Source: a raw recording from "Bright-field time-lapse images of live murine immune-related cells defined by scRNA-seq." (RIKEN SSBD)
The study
Single live mouse cells were filmed in bright field, then isolated by an automated cell picker and profiled by single-cell RNA sequencing, which gave each cell its type. One set covers three cell lines (T cell, leukemia, hematopoietic progenitor); the other covers primary peripheral blood mononuclear cells (CD4+ T, CD8+ T and B cells).

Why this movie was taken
It is one of many single-cell recordings that pair live images with a sequencing-based cell type, and was not chosen for a particular event. It shows one primary blood CD4+ T cell. Imaging was greyscale transmitted light in one focal plane (Nikon Ti2-E, 20x objective). There is no reporter; brightness is optical contrast and depends on focus. There are 30 frames, 1 min apart, from 0 to 29 min. The field is 32 x 32 µm, enlarged 4x (bicubic) to 0.08 µm per pixel, so the added pixels carry no extra detail. Contrast is fixed, and no frames were dropped or averaged. The crop appears to be re-centred on the cell (inferred), so travel across the dish cannot be read. No treatment, stimulus or control is recorded; medium, temperature and substrate are unknown.

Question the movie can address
What do the cell's outline, size and internal contrast look like over 29 min, and do they change?

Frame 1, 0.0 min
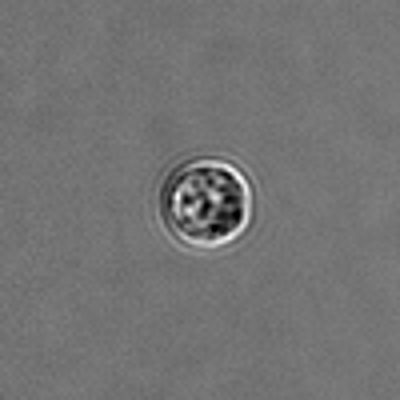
This CD4+ T cell is a small helper lymphocyte from mouse blood. Such cells normally circulate in a resting state, with a large, chromatin-dense nucleus inside a thin shell of cytoplasm that holds a few mitochondria and little else. Beneath the membrane, an actin cortex under myosin tension, linked to the membrane by ERM proteins, keeps the cell rounded. Chemokines, adhesion through integrins or antigen signalling through the T cell receptor can loosen that arrangement, so that the cell polarises, crawls or spreads. The recording tests whether this isolated cell holds its shape, size and internal texture over 29 min without any recorded stimulus; its identity comes from sequencing, not from its appearance.

At the start the cell is rounded and unpolarised, about 7 µm across, which fits a resting lymphocyte rather than an enlarged, activated blast. It shows no lamellipodium, uropod or bleb, and its smooth, continuous edge suggests an intact membrane over an evenly tensed cortex. The mottled interior probably combines clumped chromatin with overlying organelles, but focus also shapes this contrast, so I cannot assign individual patches or trace the nuclear border. One frame cannot tell whether the cell is quiescent, weakly attached or simply between movements.

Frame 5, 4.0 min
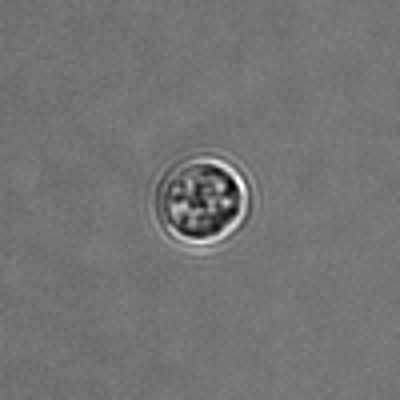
The T cell keeps its rounded, unpolarised form while the contrast within it reorganises from minute to minute. Its diameter stays near 7 µm and its edge remains continuous, with only slight, changing flattenings and no sustained protrusion. Cortical tension is therefore probably still balanced around the cell, and nothing suggests spreading or swelling.

Inside, elongated bands and a small ring-like feature at 1 min are gone by 2 min, and no patch can be followed reliably through to 4 min. Condensed chromatin is unlikely to rearrange this completely in a minute. More probably, a weakly attached cell rolls or tilts, bringing different parts of its nucleus and organelles into the focal plane. Organelle movement, nuclear rotation or small focus shifts could contribute, and one-minute sampling cannot separate them. The changing texture is thus not evidence of activation, nor by itself of active transport.

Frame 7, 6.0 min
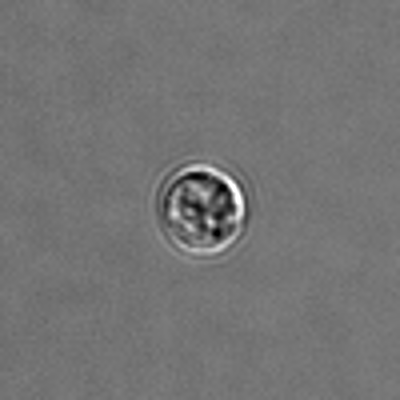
The T cell stays rounded and unpolarised while its interior again changes faster than its outline. It remains about 7 µm across, and the slight flattening along one side at 4 min is gone by 5 min, with only a faint one elsewhere at 6 min. These flat stretches depart from a circle by only about 0.2 µm, less than one camera pixel, so they say little about the actomyosin cortex beyond its holding a nearly even curve. No part of the edge develops into a leading edge or uropod.

The fine mottling at 4 and 5 min gives way at 6 min to broader patches. The pattern is not simply turned in the image plane, so tilting or rolling out of plane, or a focus change, fits better, though organelle movement may add to it. A dark arc lies just inside the brightest stretch of rim at 6 min, as it also does at 4 and 5 min. Bright and dark bands paired in this way are what a rounded edge gives in bright field, so the arc is no evidence of a cortical cap. The rim stays brighter on the same half of the cell throughout, probably from the optics rather than cell polarity.

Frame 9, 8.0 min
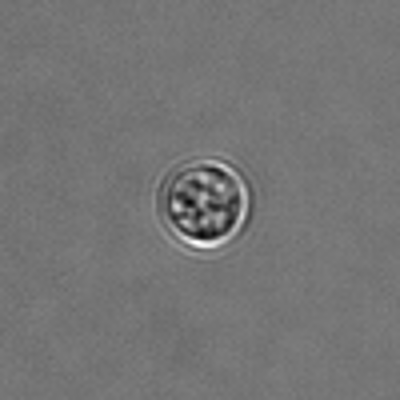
The T cell stays rounded at about 7 µm while its interior changes again within each minute. A slight corner appears on one side at 7 min and is gone by 8 min. It departs from a circle by little more than 0.1 µm, too small and short-lived to count as a protrusion, so the cell is still neither polarising nor spreading.

The dark arc seen at 6 min fades by 7 min, when the interior is banded, and by 8 min evenly scattered patches fill the cell, with dark crescents beneath two separate parts of the membrane. The stronger crescent again lies directly inside the brightest rim, so it is probably the optical partner of that rim and not a cortical cap. A weakly held cell tilting through focus, so that clumped chromatin and peripheral organelles are seen from new angles, remains the likeliest cause of the changing texture, though focus drift alone could contribute. The brightest point slides along the rim, but the same side of the cell has stayed dim since the start. That fixed asymmetry points to the illumination rather than to a polarised cell.

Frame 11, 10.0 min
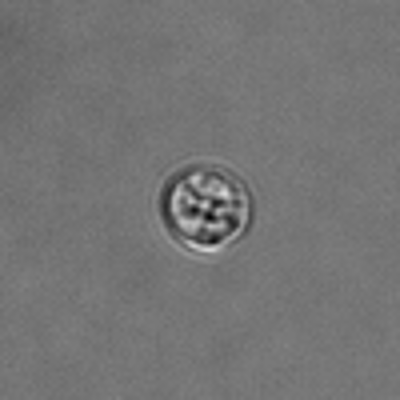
The T cell remains rounded and close to 7 µm across, but by 10 min it is seen under clearly different optical conditions, probably because the cell has shifted or tilted relative to the focal plane. The bright rim, still nearly complete at 9 min, shrinks mainly to one short arc, while a broad dark band borders another side and much of the interior brightens. A focus change can move the apparent edge as well, so this is not evidence of swelling or membrane damage.

The edge next to the remaining bright arc looks flattened at 10 min, with a slight corner where they meet. Local cortical tension or a brief contact with the substrate could do this, as could tilt, and one frame cannot tell them apart; no protrusion extends. The elongated bands beneath the membrane at 9 min give way to dark central patches, again too fast for chromatin remodelling. The cell still shows no polarity.

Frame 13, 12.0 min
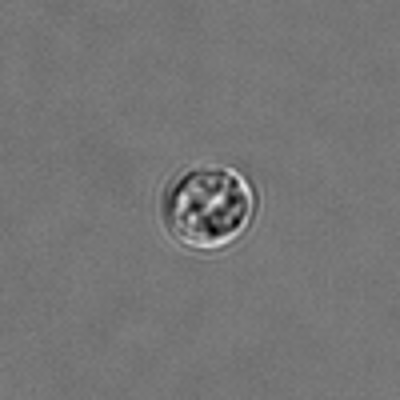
The T cell shows that the altered look at 10 min was reversible. By 11 min its bright rim is nearly complete again, the broad dark band has thinned and the interior is finely mottled with weak contrast. By 12 min a dark band partly returns on the same side and coarse patches reappear around an oblique bright streak. An unsteady tilt or height relative to focus explains this back-and-forth better than a progressive change inside the cell, and the diameter, still about 7 µm, gives no sign of swelling.

The flattened edge seen at 10 min has rounded out by 11 min, so it was not a lasting contact. At 12 min a different part of the edge looks flat, ending in a slight corner. The cortex may be yielding briefly in changing places and recovering within a minute, though a tilted, not quite spherical cell could look the same. No flattening grows into a protrusion, so the cell remains unpolarised.

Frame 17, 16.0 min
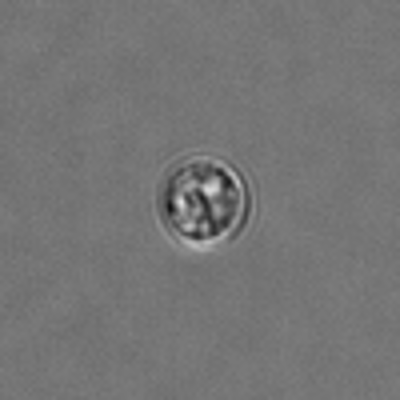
The T cell keeps its rounded form, about 7 µm across, while its internal view is replaced almost completely each minute. The flat side at 12 min is round again by 13 min. A different part of the edge looks slightly straightened at 15 min but is curved again by 16 min, in keeping with a cortex that recovers quickly from small deformations, or with a not quite spherical cell turning.

Inside, scattered bright spots at 13 min give way to roughly parallel bands at 14 min, finer mottling at 15 min, and one long, curved dark band at 16 min. That band could be a nuclear fold or a boundary between chromatin clumps seen edge-on, but a single view cannot show which. Continued tilting through focus still explains the sequence best.

At 16 min the rim blurs and bulges slightly outward at one place. This may be a small out-of-focus bulge of the cortex or only defocus; it is not yet evidence of a bleb or uropod.

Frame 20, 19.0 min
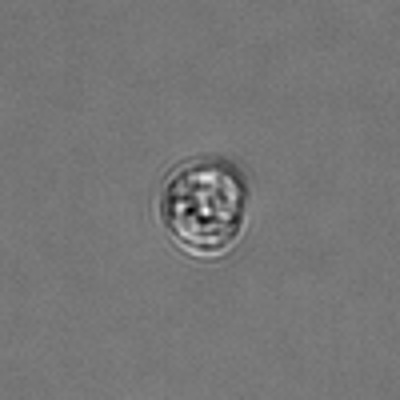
The T cell stays unpolarised through 18 min, then shows a more irregular edge at 19 min. The blurred bulge seen at 16 min is gone by 17 min, when the rim there is sharp and rounded, so it was either a brief cortical deformation or defocus, not a growing bleb or uropod. By 18 min the rim is almost complete and evenly curved.

At 19 min a dark, blurred shoulder borders one side and ends in a small corner, beyond which the edge runs straighter, making the cell slightly longer than wide. A local weakening of the cortex or a small membrane fold could produce this, but the rim also loses its brightness there, as at 10 min, so tilt or defocus remains plausible. One frame cannot establish protrusion.

Inside, the mottling keeps changing, though a bright spot lies near the centre from 17 to 19 min. The rounded cell may be focusing light like a lens, so I would not read it as a persistent organelle.

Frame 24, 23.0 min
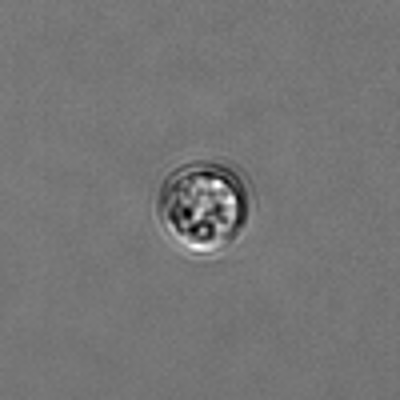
The T cell recovers its rounded outline and remains unpolarised, so the shoulder at 19 min did not become a protrusion. The shoulder is gone by 20 min, although the outline is then still about a sixth longer than wide, with a blurred edge. At 22 min the lower sides look straighter and meet in a blunt corner, but the edge is round again at 23 min. The cortex probably restores the shape after small, brief deformations, though tilt of a not quite spherical cell could look the same. The diameter stays near 7 µm, with no sign of swelling.

From 20 to 23 min the bright arc keeps the side it has mostly held since about 8 min, while the rest of the rim, bright for most of the earlier recording, stays dim or dark. This resembles the state at 10 min but lasts longer, probably reflecting a steadier tilt or focus offset rather than molecular polarity.

Inside, dark oblique streaks at 20 min give way to scattered patches, then finer mottling. The central bright spot is lost by 20 min, which weakens my lens explanation unless focus shifted. The small ring at 23 min could be a vesicle, or diffraction around a granule.

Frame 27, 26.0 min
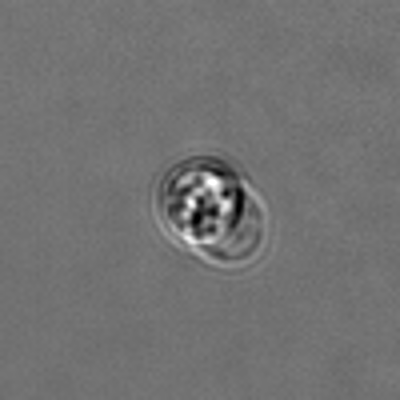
The T cell is joined within one minute by a large, pale, smooth contour, either a very large bleb or a second rounded body lying against it. The edge is still round at 24 min, but by 25 min a pale dome extends about 3 µm from one side. It is part of a circle 6.4 to 7 µm wide, as wide as the T cell's own rim. In primary T cells made to bleb by lowering Arp3, blebs average about 3 µm, expanding in about 19 s and retracting in about 32 s (PMC7028084). A bleb as big as the cell would hold about as much as the cell itself, yet the body has not narrowed.

At 26 min the circle projects slightly less and faint bands cross it. Its far side can be traced across the body, and the dark crescent at its base is the body's own edge, which already looked dark there at 23 and 24 min. Two overlapping objects, for example the T cell and an emptied or dying blood cell, therefore fit better than cytosol pouring through a gap in the cortex.

A neighbour's arrival was not seen: nothing else was in focus in the field at 24 min, so it would have had to settle from another height, lie hidden above or below, or drift in very fast. A giant bleb from stress or early death thus remains possible.

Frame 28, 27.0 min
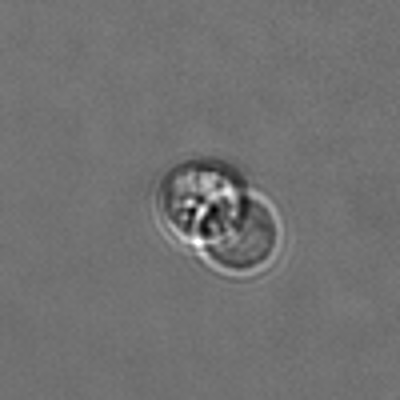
The T cell and the pale body beside it are now seen farthest apart, and the pale contour has shifted without growing. It projects almost 4 µm, up from about 3 µm, but its circle is still about 6.7 µm wide, within the 6.4 to 7 µm range of the two minutes before. A bleb inflated by internal pressure should widen as it fills. A body of fixed size sliding or tilting relative to the T cell explains the longer profile better. Much of its hidden side can be followed as a bright curve across the T cell, as expected when one transparent object overlaps another.

The T cell body keeps its width, so it shows no loss of the volume needed to fill such a sphere. Water entry could supply that volume to a bleb, and membrane could come from unfolding microvilli, so a giant bleb is not excluded. The interior of the pale body has little texture, which suggests that it lacks a dense nucleus. It could be an emptied or dying neighbour, but nothing here identifies it. The continuous edges show no sign of bursting.

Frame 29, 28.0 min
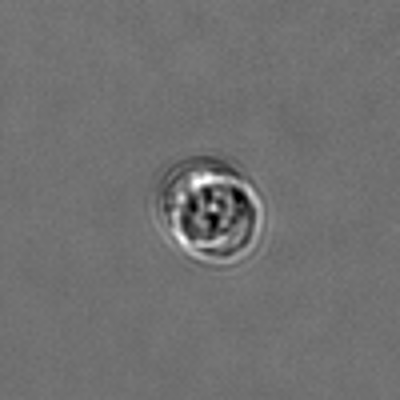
The T cell and the pale round body now lie almost one over the other. The pale contour projects only about 1 to 1.5 µm, down from almost 4 µm, because its centre has come to roughly 2 µm from the cell's centre instead of about 3.5 µm. It has not shrunk: a nearly complete bright-edged circle still about 6.6 µm wide crosses the T cell, with a crescent of the cell showing beyond it. A retracting bleb would become smaller and leave a single edge, so retraction is unlikely within this minute.

A weakly held T cell rolling with a large bleb attached could bring the two into line, and so could a separate body moving over or under the cell. The complete circle and its constant width fit a separate body slightly better, but one focal plane cannot show whether the two membranes are continuous.

Both outlines are unbroken, so nothing indicates rupture. The dark patches inside now mix both parts in projection, so they do not show organelles entering a bleb or chromatin condensing.

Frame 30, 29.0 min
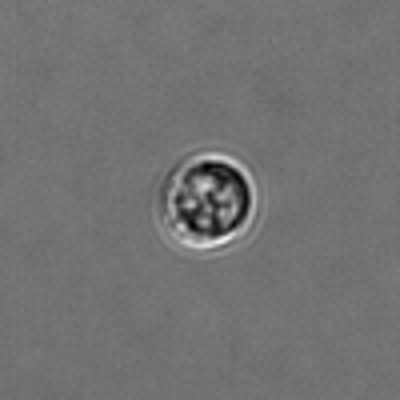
The T cell ends the recording looking nearly round again, most simply because the pale body lies almost exactly over or under it. The crescent beyond it is almost gone, and one bright rim about 6.7 µm across, as wide as the pale circle at 28 min, replaces most of the double outline. Only a thin, faint margin with a small bright spot remains along one side, probably the edge of whichever body lies behind. The cell may equally be alone again, the other body having left or, if it was a bleb, having been drawn back in by a rebuilt cortex. A bright rim also encircled most of the lone cell in the first minutes, so the rim does not decide between these.

The coarse bright patches and thick dark band beneath the rim could come from two stacked parts or from focus, so they do not show chromatin condensation. The continuous edge gives no sign of rupture. Over 29 min the cell itself showed no sustained polarity or clear swelling. The large contour near the end may not have belonged to it, so it is weak evidence of either injury or motility.

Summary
A resting CD4+ T cell holds its shape through an actomyosin cortex that is tied to the membrane and balances internal pressure around a large nucleus. Here the cell stayed rounded, about 7 µm across, from 0 to 24 min. Most flattenings and corners were no deeper than about 0.3 µm and passed within a minute or two; the clearest was a shoulder at 19 min. No leading edge or uropod formed. The interior pattern changed almost every minute, probably too fast for chromatin remodelling, so a weakly held cell was probably tilting or rolling through focus.

At 25 min a pale, smooth contour appeared, projecting about 3 µm from one side and almost 4 µm at 27 min. It was part of a circle 6.4 to 7 µm wide, as large as the T cell, and kept about that width while its offset from the cell changed. At 26 to 28 min its far side crossed the body, which did not narrow. A second rounded body overlapping the T cell explains this better than an ordinary bleb, although a giant bleb on a rolling cell is not excluded. By 29 min a single, nearly round outline remained, with either full overlap or separation behind it.

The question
The movie answers the question partly. The cell's outline is nearly round from 0 to 24 min apart from small, brief irregularities. A large pale contour lies beside it at 25 to 27 min, makes a double edge at 28 min and is nearly lost at 29 min, but the movie does not show whether that contour belongs to the cell. Projected size is answered fairly well: the body stays near 7 µm (compare 0, 8, 16 and 27 min). Volume is unknown because height is unseen. Internal contrast plainly changes, but its cause is not resolved: one focal plane and one-minute sampling cannot separate rolling, focus shift and organelle movement.

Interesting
1. The late pale contour could be a neighbouring, perhaps emptied or dying, blood cell, or a giant bleb. I moderately favour a second body, because in primary T cells made to bleb by lowering Arp3, blebs average about 3 µm and come and go within about a minute (PMC7028084), whereas this circle was cell-sized and of nearly constant width. Against it, no neighbour was visible at 24 min. Labelling membrane, cytosol and DNA, with annexin V and a viability dye, would show whether the two share a cytoplasm and whether either is dying.

2. The contour came into line with the cell within two minutes without shrinking between 27 and 28 min. The cell may have rolled with it, or the other body may have slid over or under. Fast focal stacks with a membrane dye would show which, and whether it was already stacked on the cell before 25 min.

3. The interior was replaced in view each minute while the outline barely changed: successive frames resembled each other hardly more than frames many minutes apart. This suggests a poorly anchored cell that keeps reorienting, and I am moderately sure. Tracking labelled chromatin and mitochondria in three dimensions, with cells left free or tethered by a non-activating coating, would separate whole-cell rotation, nuclear rotation and organelle transport.

